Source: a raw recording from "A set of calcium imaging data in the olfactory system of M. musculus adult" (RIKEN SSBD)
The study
In vivo two-photon GCaMP imaging of the adult mouse olfactory system, from sensory neurons to mitral/tufted cells, comparing activity during nasal airflow and during odors at several dilutions.

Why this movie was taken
It is one trial of a concentration series that also has blank, valeraldehyde-mixture and other benzaldehyde-mixture trials. The mouse is tracheotomized, with artificial sniffing (one cycle per 0.6 s, inferred). GCaMP3 reports calcium in mitral/tufted cells, inferred to be dendrites in glomeruli; no structure is labelled. The odor is a mixture containing benzaldehyde, 1:300 (from the file label; proportions unknown). Both panels show the same 509 x 24 µm strip, 0.66 µm per displayed pixel. Top: fluorescence, fixed contrast. Bottom: dF/F against the mean of 48-53 s: black no change, red +30%, yellow +80%, white +150% or more, blue -25%, cyan -50%. There are 207 frames, 0.106 s apart, each the mean of 3 scans, from 48.0 to 69.8 s of a 73 s recording. Odor onset, about 55 s, is inferred from signal timing in sampled trials; offset is not given. No sniff trace, and no motion or bleaching correction, so brightness changes may partly reflect movement. Detector offset is not subtracted, and the 4 µm blur hides fine detail.

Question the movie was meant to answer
Does fluorescence along the strip change with sniffing or around the inferred odor time, and if so where, when and in which direction?

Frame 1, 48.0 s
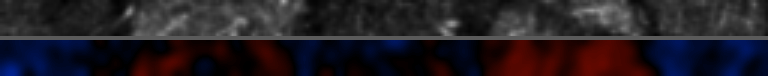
The strip probably crosses several olfactory bulb glomeruli, where mitral and tufted cells spread their dendritic tufts to receive glutamate from sensory axons that, as known from other work, mostly share one odorant receptor. Local interneurons inhibit both the axon terminals and the tufts, so each glomerulus's output reflects excitation and inhibition together. Airflow alone can drive this circuit, because many sensory neurons also respond to mechanical pressure. Here a pump draws air through the nose every 0.6 s or so, independently of the animal's breathing. The experiment asks how a benzaldehyde-containing mixture alters that airflow-paced activity. GCaMP3 reports the dendritic calcium, though it blurs individual spikes.

The circuit is now in its pre-odor state, about 7 s before the inferred onset. Two brighter, finely textured territories, each roughly 110 µm across, are plausibly separate glomerular tufts, with dimmer neuropil between and beside them. Both sit modestly above their own baseline average, the second more uniformly, while several neighbouring stretches, especially at the two ends, sit slightly below. Mitral/tufted dendrites therefore probably already carry uneven calcium without odor, perhaps at different phases of the sniff. One frame cannot separate this from ongoing spontaneous activity, slow drift or tissue movement; repetition at the sniff period would.

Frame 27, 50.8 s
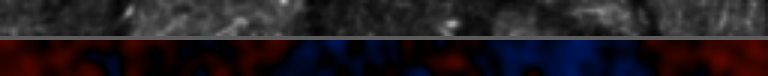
Mitral/tufted dendrites appear to be following the artificial sniff before any odor, with each territory keeping its own timing. The second bright territory is raised at 48.5, 49.1, 49.7 and 50.3 s and low at 48.8, 49.5, 50.1 and 50.7 s, a steady 0.6 s cycle of about 10% either way. The tissue beyond it, at that end of the strip, does nearly the reverse, lowest at 49.2 and 49.8 s and raised at 48.8, 50.1 and 50.7 s. So regular a repeat at the pump's period favors sniff-locking over slow drift or random spontaneous activity.

The first bright territory swings less, about 6-7%, and largely overlaps with the second, but is already mildly raised at 49.0 s, when the second is low, so it probably rises slightly earlier in the cycle. Different receptor inputs and local inhibition could each set such phases; in other mouse recordings without odor, sniff-locking is attributed partly to mechanosensation by sensory neurons [PMC7378796]. Fine processes stay laterally in place, but pump-paced focus shifts remain possible.

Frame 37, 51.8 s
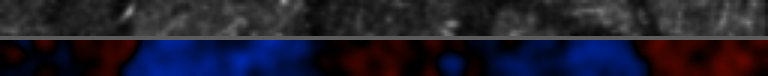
The mitral/tufted tufts are most likely being driven and released once per artificial sniff. The second bright territory brightens by 51.0 s, falls below average by 51.3 s, is raised again at 51.5-51.6 s and drops by 51.8 s, so the 0.6 s cycle continues unchanged. The tissue beyond it at that end of the strip does the opposite each time, with the sign changing sharply at the territory's edge, as expected if separate glomeruli keep separate phases.

The first territory probably leads: it is slightly raised at 50.8 s while the second is low, and already slightly low at 51.6 s while the second is still high.

The drop from 51.6 to 51.8 s is quick for GCaMP3, whose signal usually takes a few tenths of a second to decay, so pump-paced focus shifts may contribute alongside calcium.

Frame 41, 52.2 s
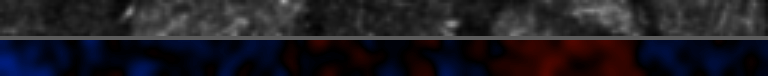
The mitral/tufted dendrites pass through most of another cycle, and the first bright territory again runs slightly ahead. Part of it has already returned to its average at 51.9 s, while the second is still low. Both are raised at 52.0 s, but by 52.2 s the first has slipped slightly below average, with the second still high after its strongest point at 52.1 s. The first tuft's calcium therefore rises and ends a little earlier, by a fraction of a frame to one frame (roughly 0.06 s across the airflow cycle), perhaps because its sensory axons respond sooner to airflow or because local inhibition ends its response sooner.

Tissue at both ends of the strip runs nearly opposite, raised at 51.9 s and slightly low by 52.1-52.2 s. With a 0.6 s cycle, this could be sniff-paced inhibition or excitation arriving half a cycle later.

The staggered timing argues against one uniform focus shift, but the one-frame rise of the second territory leaves some movement contribution possible.

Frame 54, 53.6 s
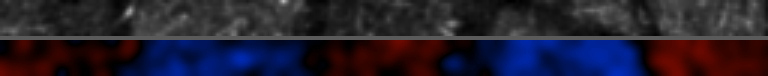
The mitral/tufted dendrites continue their airflow-paced cycle for just over two more sniffs, still before the inferred odor onset. The second bright territory is raised at 52.2, 52.7 and 53.4 s and clearly low at 52.4 and 53.6 s, fitting a 0.6 s rhythm.

The dim neuropil between the two bright territories also follows the sniff, weakly (about 3% either way) and in the opposite phase. It is raised at 52.4 and 53.6 s, when both bright tufts are low, so in-phase and counter-phase domains alternate along the strip. The first tuft's lead also holds: it is low at 52.9 s with the second near average, and partly raised at 53.2 s with the second still low.

Staggered receptor input or local inhibition could produce this. Because values are relative to each region's own mean, a low may simply be the trough between responses, not inhibition. Focus shifts remain a rival, since bright territories dim as dimmer tissue brightens, although the fairly bright far end also follows the counter-phase. The rhythm shows no lasting change yet.

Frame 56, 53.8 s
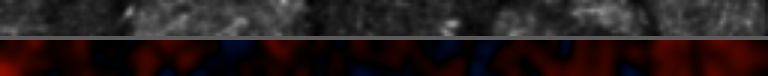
The mitral/tufted tufts leave the trough and begin the rise of the next airflow-driven response, still more than a second before the inferred odor onset. The first bright territory again moves first: by 53.7 s its low has broken into patches and parts are back at average, while the second is still almost uniformly low. The second then crosses to slightly above average by 53.8 s, when the first is patchily raised. A rise within about 0.1 s is plausible for calcium entering during a spike burst, and probably reflects sensory axons releasing glutamate as airflow reaches the epithelium.

The tissue at the far end is strongest near 53.7 s and remains raised at 53.8 s, so for a moment it is high together with the second tuft. Its phase is therefore offset rather than an exact mirror image, which slightly weakens a simple focus shift that trades one region's brightness for another's, without excluding movement. The neuropil between the tufts meanwhile falls back toward average.

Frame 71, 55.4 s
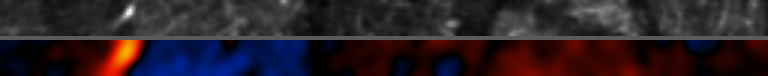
The mitral/tufted network shows its first event beyond the airflow rhythm. A thin, slanted process along the edge of the first bright territory, near its average until 55.2 s, rises to about +35-40% at 55.3 s and +55-60% by 55.4 s. It is probably a dendrite, or a few, of mitral/tufted cells, taking in calcium as odor-activated sensory axons drive a spike burst. The timing, just after the inferred onset, fits an odor response, but two frames cannot exclude a spontaneous burst. Movement is less likely as the cause, because the process brightens in place while its neighbours change little.

Until then the tufts keep their cycle: the second territory is low at 54.1-54.3 and 54.9 s and raised at 54.6 and 55.2 s. It dips just below average at 55.3 s but is back near +9% at 55.4 s, when its airflow trough was due, which may be the first sign of an odor response there too. At 55.4 s the first is broadly low. That low is no deeper than the pre-odor troughs, so local inhibition triggered by the odor is possible but not yet needed to explain it.

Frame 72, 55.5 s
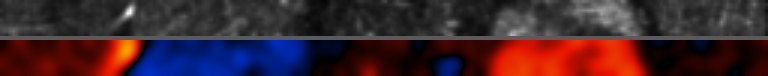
The second bright territory now joins the odor response: its mitral/tufted dendrites probably take in calcium together as odor-activated sensory axons release glutamate throughout the glomerulus. Nearly the whole tuft rises from about +9% to +30% in 0.1 s, beyond its pre-odor swings, and stops sharply at its borders, as expected if one receptor's input drives a shared set of principal cells. It also rises when the airflow rhythm predicted a trough, about 0.6 s after the low at 54.9 s. Its fine texture brightens in place, so movement is an unlikely main cause.

The slanted process stays near +55%, which makes a brief flicker unlikely and suggests that it responded slightly before the second tuft. The first tuft itself sinks to about -13%, slightly below its deepest pre-odor trough and almost uniformly. Odor-recruited interneurons may be starting to hold it down, but it is also close to its airflow trough; failure to rise over the next few frames would favor inhibition.

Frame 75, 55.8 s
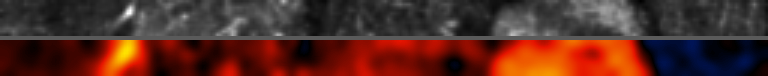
The odor response now spans the airflow cycle in the second bright territory, while the first tuft passes through a brief suppression. The second tuft climbs to about +45-50% by 55.6-55.7 s and eases only slightly by 55.8 s, so its expected trough is filled in. Sustained or repeated glutamate release from odor-activated axons probably causes this, helped by GCaMP3's slow decay. The slanted process stays high and reaches about +70%.

The first tuft is held near -15% until 55.7 s, below any pre-odor trough and just when its next airflow peak was due, then turns positive, about +10%, by 55.8 s, with fine branches brightening in place. Losing an airflow peak favors brief inhibition at odor onset, probably by interneurons recruited by the second tuft or other early glomeruli, over an ordinary trough, although a sudden loss of axonal drive would look the same.

The neuropil between the tufts jumps in the same frame to about +20%, close to when its own airflow peak was due, so odor input may be amplifying its usual timing. So sudden a rise may include movement, but the second tuft and the slightly low far end do not rise with it.

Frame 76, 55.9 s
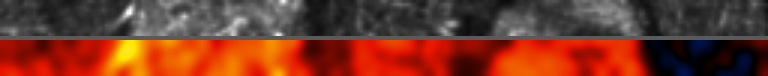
The first bright territory's mitral/tufted tuft now joins the odor response: calcium rises across nearly its whole width, from about +10% to roughly +45% in 0.1 s. This is far beyond its pre-odor swings. Its branches brighten in place and the rise stops sharply at the tuft's far border, while the second tuft eases to about +35%, all of which argues against a shared focus shift.

The odor has also reversed the order. Under airflow the first tuft led by less than 0.1 s; now it follows the second by about 0.4 s. Its sensory axons may respond more slowly to this mixture, or the brief early low may reflect inhibition that delayed its output within the sniff; the frames cannot separate these.

The slanted process stays near +80%, and the neuropil between the tufts rises to near +30%, so its jump was not a one-frame flicker. The far end drifts back toward average, without a clear response.

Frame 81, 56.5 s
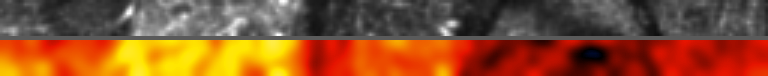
Odor-driven excitation is now spreading across the strip and being repaced by the sniff, so each glomerulus settles into its own rhythm. The first tuft peaks near +65% at 56.1 s, eases to about +50% by 56.4 s and climbs again to about +75% at 56.5 s. Fresh glutamate release on each inhalation probably adds to calcium that has not yet cleared. Its dip falls where the airflow rhythm would have put a peak, near 56.3 s, so the odor probably drives this tuft at a different moment of the sniff than airflow does. The neuropil between the tufts runs about 0.1 s ahead, highest at 55.9-56.1 s, lowest at 56.3 s and near +45% by 56.5 s.

Tissue beyond the slanted process, at the near end, is recruited at 56.0-56.2 s to about +45-55%, so another mitral/tufted domain probably responds. The far end climbs gradually to about +30% by 56.4 s, more than twice its airflow swings, so it probably gives a weak, late response.

The second tuft holds near +35% until 56.3 s, then drops to about +15%. Its early input may be fading or local inhibition cutting it short, and movement could add to so quick a fall.

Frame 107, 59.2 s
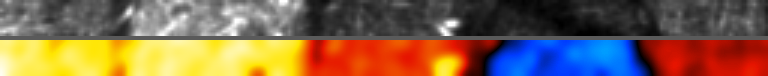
The odor response splits into opposite outcomes: mitral/tufted dendrites at the near end and in the first tuft gain calcium, while the second tuft is suppressed. After its early excitation, the second tuft crosses below baseline by 57.1 s, is near -20% by 57.9 s and sinks gradually to about -30% by 59.0 s. It stays low through over three sniff periods, ends deeper than its pre-odor troughs and almost loses its rhythm, so its fall at 56.5 s probably began a lasting suppression. Interneurons recruited by active glomeruli may inhibit its dendrites or sensory axons; adapting axons, or mixture components that block its receptor, as antagonism described in other mice does [PMC7335155], could do the same.

The first tuft and the near end now swing together once per sniff, from about +75% to peaks that level off near +115% by 57.9 s, with maxima at 57.9, 58.5 and 59.1 s. Input paced by each inhalation on calcium that never fully clears explains this. These peaks come about 0.2 s earlier in the cycle than the first tuft's airflow peaks did. The neuropil between the tufts swings between about +30 and +70%, each peak about 0.1 s before theirs, though its peak height takes longer to build up. Odor input thus probably gives each domain its own sniff phase.

Suppression stops at the tuft's borders while a small bright structure beside it reaches about +75% in place, making focus drift an unlikely main cause.

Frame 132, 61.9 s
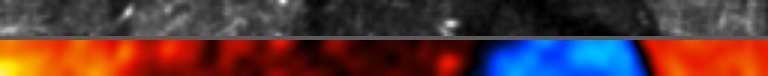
The excitatory drive that sustained the odor response collapses, while the second tuft stays suppressed. The first tuft's mitral/tufted dendrites keep swinging once per sniff between about +75 and +115% through 61.0 s, in step with the near end. At the next cycle the near end still peaks, near +95% at 61.5 s, but the first tuft only stalls near +65% and then falls to about +15% by 61.9 s. The neuropil between the tufts, which had swung between about +35 and +75%, also returns close to baseline. The missed peak marks the loss of inhalation-paced drive at about 61.3 s, roughly 6 s after the response began. Odor has probably ended or sensory axons have stopped releasing glutamate, with GCaMP3 then clearing in a few tenths of a second. The near end falls later, keeping about +50%.

The second tuft remains near -35%, so its suppression outlasts its neighbours' strong activity; lingering inhibition or reduced axonal drive could sustain it. The far end instead rises from about +20-25% to about +40%, perhaps a slow response or release from inhibition. These divergent changes argue against a shared focus shift.

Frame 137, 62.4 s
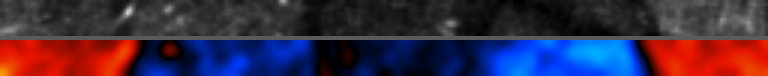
The first tuft's mitral/tufted dendrites pass from losing excitation into a mild undershoot. Their calcium falls from about +15% at 61.9 s, through baseline near 62.1 s, to roughly -10% by 62.3-62.4 s. The fall slows toward the end and shows no inhalation-paced rise over nearly one sniff period, so this glomerulus has probably lost its airflow drive along with the odor. Adapted sensory axons, lingering interneuron inhibition or an after-hyperpolarization could each do this, but pre-odor troughs were as deep, so the next cycle must show whether the low lasts. The neuropil between the tufts dips only to about -5%.

One small structure within the first tuft stays near +15%, perhaps a process whose calcium clears more slowly or that is still being driven.

The near end declines more slowly, from about +50% to +30%, with a small rise at 62.0 s. The far end peaks slightly at 62.0-62.1 s and returns to about +30%, so both are probably still following the sniff. The second tuft remains near -30 to -35%, with almost no sniff modulation, consistent with continued suppression.

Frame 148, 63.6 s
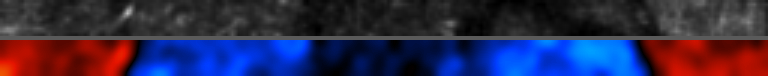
The first tuft's mitral/tufted dendrites have settled into a lasting post-response low rather than a sniff trough. They sink from about -13 to -20% over two sniff periods, broken only by a slight rise at 63.2-63.3 s, far weaker than their pre-odor swings. Its small lingering structure falls from about +15% to baseline by 62.8 s and below by 63.6 s, more like a slowly clearing calcium signal than continued drive.

Airflow still reaches the circuit. Both ends of the strip swing together, high near 62.6 and 63.3 s and low at 62.9 and 63.6 s, on decaying elevations of roughly +45% to +20% at the near end and +33% to +20% at the far end. The nearly missing rhythm in the first tuft is therefore local. Adapted sensory axons or lasting interneuron inhibition could silence it. The second tuft remains near -30 to -35%, with only a faint swing of about 2%, highest at 62.8 and 63.4 s, after the ends have peaked. The neuropil between the tufts stays near baseline. Such unequal changes make a shared movement artifact less likely.

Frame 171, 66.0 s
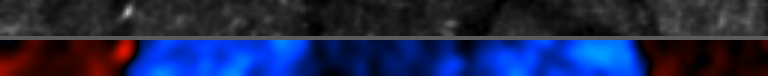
The strip's two ends lose their residual excitation while both tufts stay low, so recovery is proceeding separately in each glomerular domain. The ends still follow the airflow in step, raised near 64.4, 65.1 and 65.7 s and low near 64.7, 65.4 and 66.0 s, but the near end's highs shrink from about +28% to +18% and the far end sinks from about +20% to near baseline. The slanted process remains near +20% as the tissue around it fades, perhaps a dendrite with persistent drive or slow calcium clearance.

The first tuft sinks slightly further, to about -25%, with almost no rhythm. The second has begun a slow climb, from about -31% to -27% on average, and again swings faintly with each sniff, highest at 64.0, 64.7, 65.2 and 65.9 s, nearly opposite to the ends as before the odor. Its airflow drive is thus probably returning while suppression persists, deepest, near -37 to -40%, in the part beside the far border. Lasting inhibition or adapted axons could still be removing the first tuft's airflow-driven calcium, which GCaMP3 probably never fully cleared between pre-odor sniffs. The sharp borders make uniform bleaching an unlikely cause.

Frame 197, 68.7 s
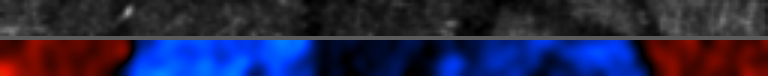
The second tuft's mitral/tufted dendrites recover further, and their airflow rhythm grows, while the first tuft stays silent, so suppression is ending separately in each glomerulus. The second tuft climbs from about -27% to swings between roughly -15 and -24%. An inner patch nears -7%, while the part beside the far border rises from about -37% to between -22 and -30%.

Its swings are about 4% either way, under half their pre-odor size. They are highest at 66.5, 67.1, 67.7, 68.3 and 68.9 s and low at 66.2, 66.8, 67.3, 67.9 and 68.6 s, nearly opposite to the ends of the strip, so the tuft has regained close to its old sniff phase. Fading inhibition or returning airflow drive could each allow this. The first tuft stays near -25 to -27% without rhythm.

Both ends fluctuate together, raised near 66.2, 66.9, 67.5, 68.1 and 68.7 s. The slanted process fades from about +20% to near +5%, suggesting that its residual calcium is clearing. The opposite trends argue against shared drift.

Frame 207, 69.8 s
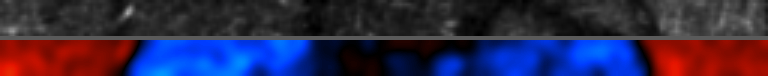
Airflow-driven activity persists at both ends of the strip and in the second tuft, while the first tuft remains silent about 8 s after the strong excitation collapsed. The ends swing together, raised at 68.7, 69.3 and 69.8 s and low at 69.0 and 69.5 s, close to the 0.6 s sniff, with highs of about +10 to +20%. Pumped air therefore still reaches the sensory epithelium.

The second tuft does the reverse, highest near -14% at 68.9 and 69.5 s and lowest near -22% at 69.2 and 69.7 s, deepest beside the far border. Its counter-phase airflow rhythm is therefore back, at under half its former size and on a baseline that is still low. The first tuft stays near -27% without rhythm. Long-lasting interneuron inhibition or adapted axons confined to that glomerulus could explain this. Bleaching or slow focus drift should contribute little, since a blank trial of the same strip ends only about 5% down in both tufts.

The slanted process, which had been fading, stands out again near +22 to +25% at 69.0 and 69.5 s, when its surroundings are low, so it probably follows the sniff at a different phase. The neuropil between the tufts stays near baseline.

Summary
Sensory axons excite mitral/tufted dendrites within glomeruli while interneurons restrain both, and airflow and odor share this circuit. From 48 to 55 s, before the inferred odor onset, dendritic calcium in both bright tufts followed the 0.6 s artificial sniff, by about 6% in the first and 10% in the second. The first led by about 0.06 s, while the neuropil between them and the far end ran nearly in counter-phase. At 55.3 s a slanted process brightened, then the second tuft at 55.4-55.5 s; the first dipped below its usual troughs, then rose at 55.8-55.9 s. The first tuft's excitation lasted, swinging with each sniff between about +75 and +115% from 57.9 s. The second fell below baseline by 57.1 s and sank to about -35%. At about 61.3 s the first tuft missed a sniff peak and its excitation collapsed, probably because the odor ended; a low of about -15 to -27% almost without rhythm followed. The ends lost their excitation slowly and still followed the sniff at 69.8 s. By then the second tuft had partly recovered, with its counter-phase rhythm back at under half size.

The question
Yes for both. Before 55 s, swings of about 3-12% repeat every 0.6 s all along the strip, with opposite signs in neighbouring domains (49.7 and 53.6 s). Without a sniff trace, the link to the pump is inferred; no lateral shift is detectable at that rhythm, but focus changes may contribute. In the blank trial the first tuft keeps the same rhythm but the second barely has one, so part of the second's may be lingering odor or a changed state rather than airflow itself. From 55.3 s, changes far exceed those swings: the slanted process, both tufts, the intervening neuropil and the near end rise (56.0 s), and the far end rises weakly and late. The second tuft then reverses to suppression (57.1 s onward), and the first falls below baseline after its excitation (62.4 and 69.8 s). Sharp borders and opposite signs argue against shared movement. The blank shows neither large excitation nor these lows, ending only about 5% down in the tufts, so bleaching explains little; its neuropil does rise by up to about 20% over the same seconds, so part of that region's response may be to switching the air stream. A benzaldehyde-mixture trial at 1:900 repeats the first tuft's early dip, rise and late low. Valeraldehyde mixtures also suppress the second tuft, so that effect is not specific to benzaldehyde.

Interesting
1. The second tuft switched from excitation to suppression within about 2 s, while its neighbours stayed active. At 1:900 the same tuft stayed excited through the odor, declining slowly, and was raised again afterwards, so the suppression probably grows with concentration. Lateral inhibition could do this: glomeruli whose output falls at higher concentration are described in awake mice and need inhibition between glomeruli in a model [PMC11908152]. Loss of axonal drive or receptor antagonism could too. The switch is clear, its mechanism unknown. Imaging sensory axons and dendrites together, with local GABA receptor block, would help separate these.

2. Odor changed when in the sniff the first tuft fires. Its peaks moved about 0.2 s earlier in the cycle, into step with the near end, while the neuropil peaked about 0.1 s before both. The 1:900 trial shows the same shift and the blank does not. At odor onset, though, the first tuft followed the second by about 0.4 s, after a brief low that may be inhibition. Sniff phase might therefore help distinguish odor from airflow. The shift is well supported; its cause is not. A sniff trace, faster imaging and varied onset phase would test it.

3. After the response, the first tuft almost lost its airflow rhythm for about 8 s, while the ends kept theirs and the second tuft regained its own. Receptor-specific adaptation or lasting inhibition could filter out airflow after a strong odor. The loss is fairly certain, since the blank keeps the rhythm throughout. Longer recordings, motion correction and varied odor duration would test its cause.

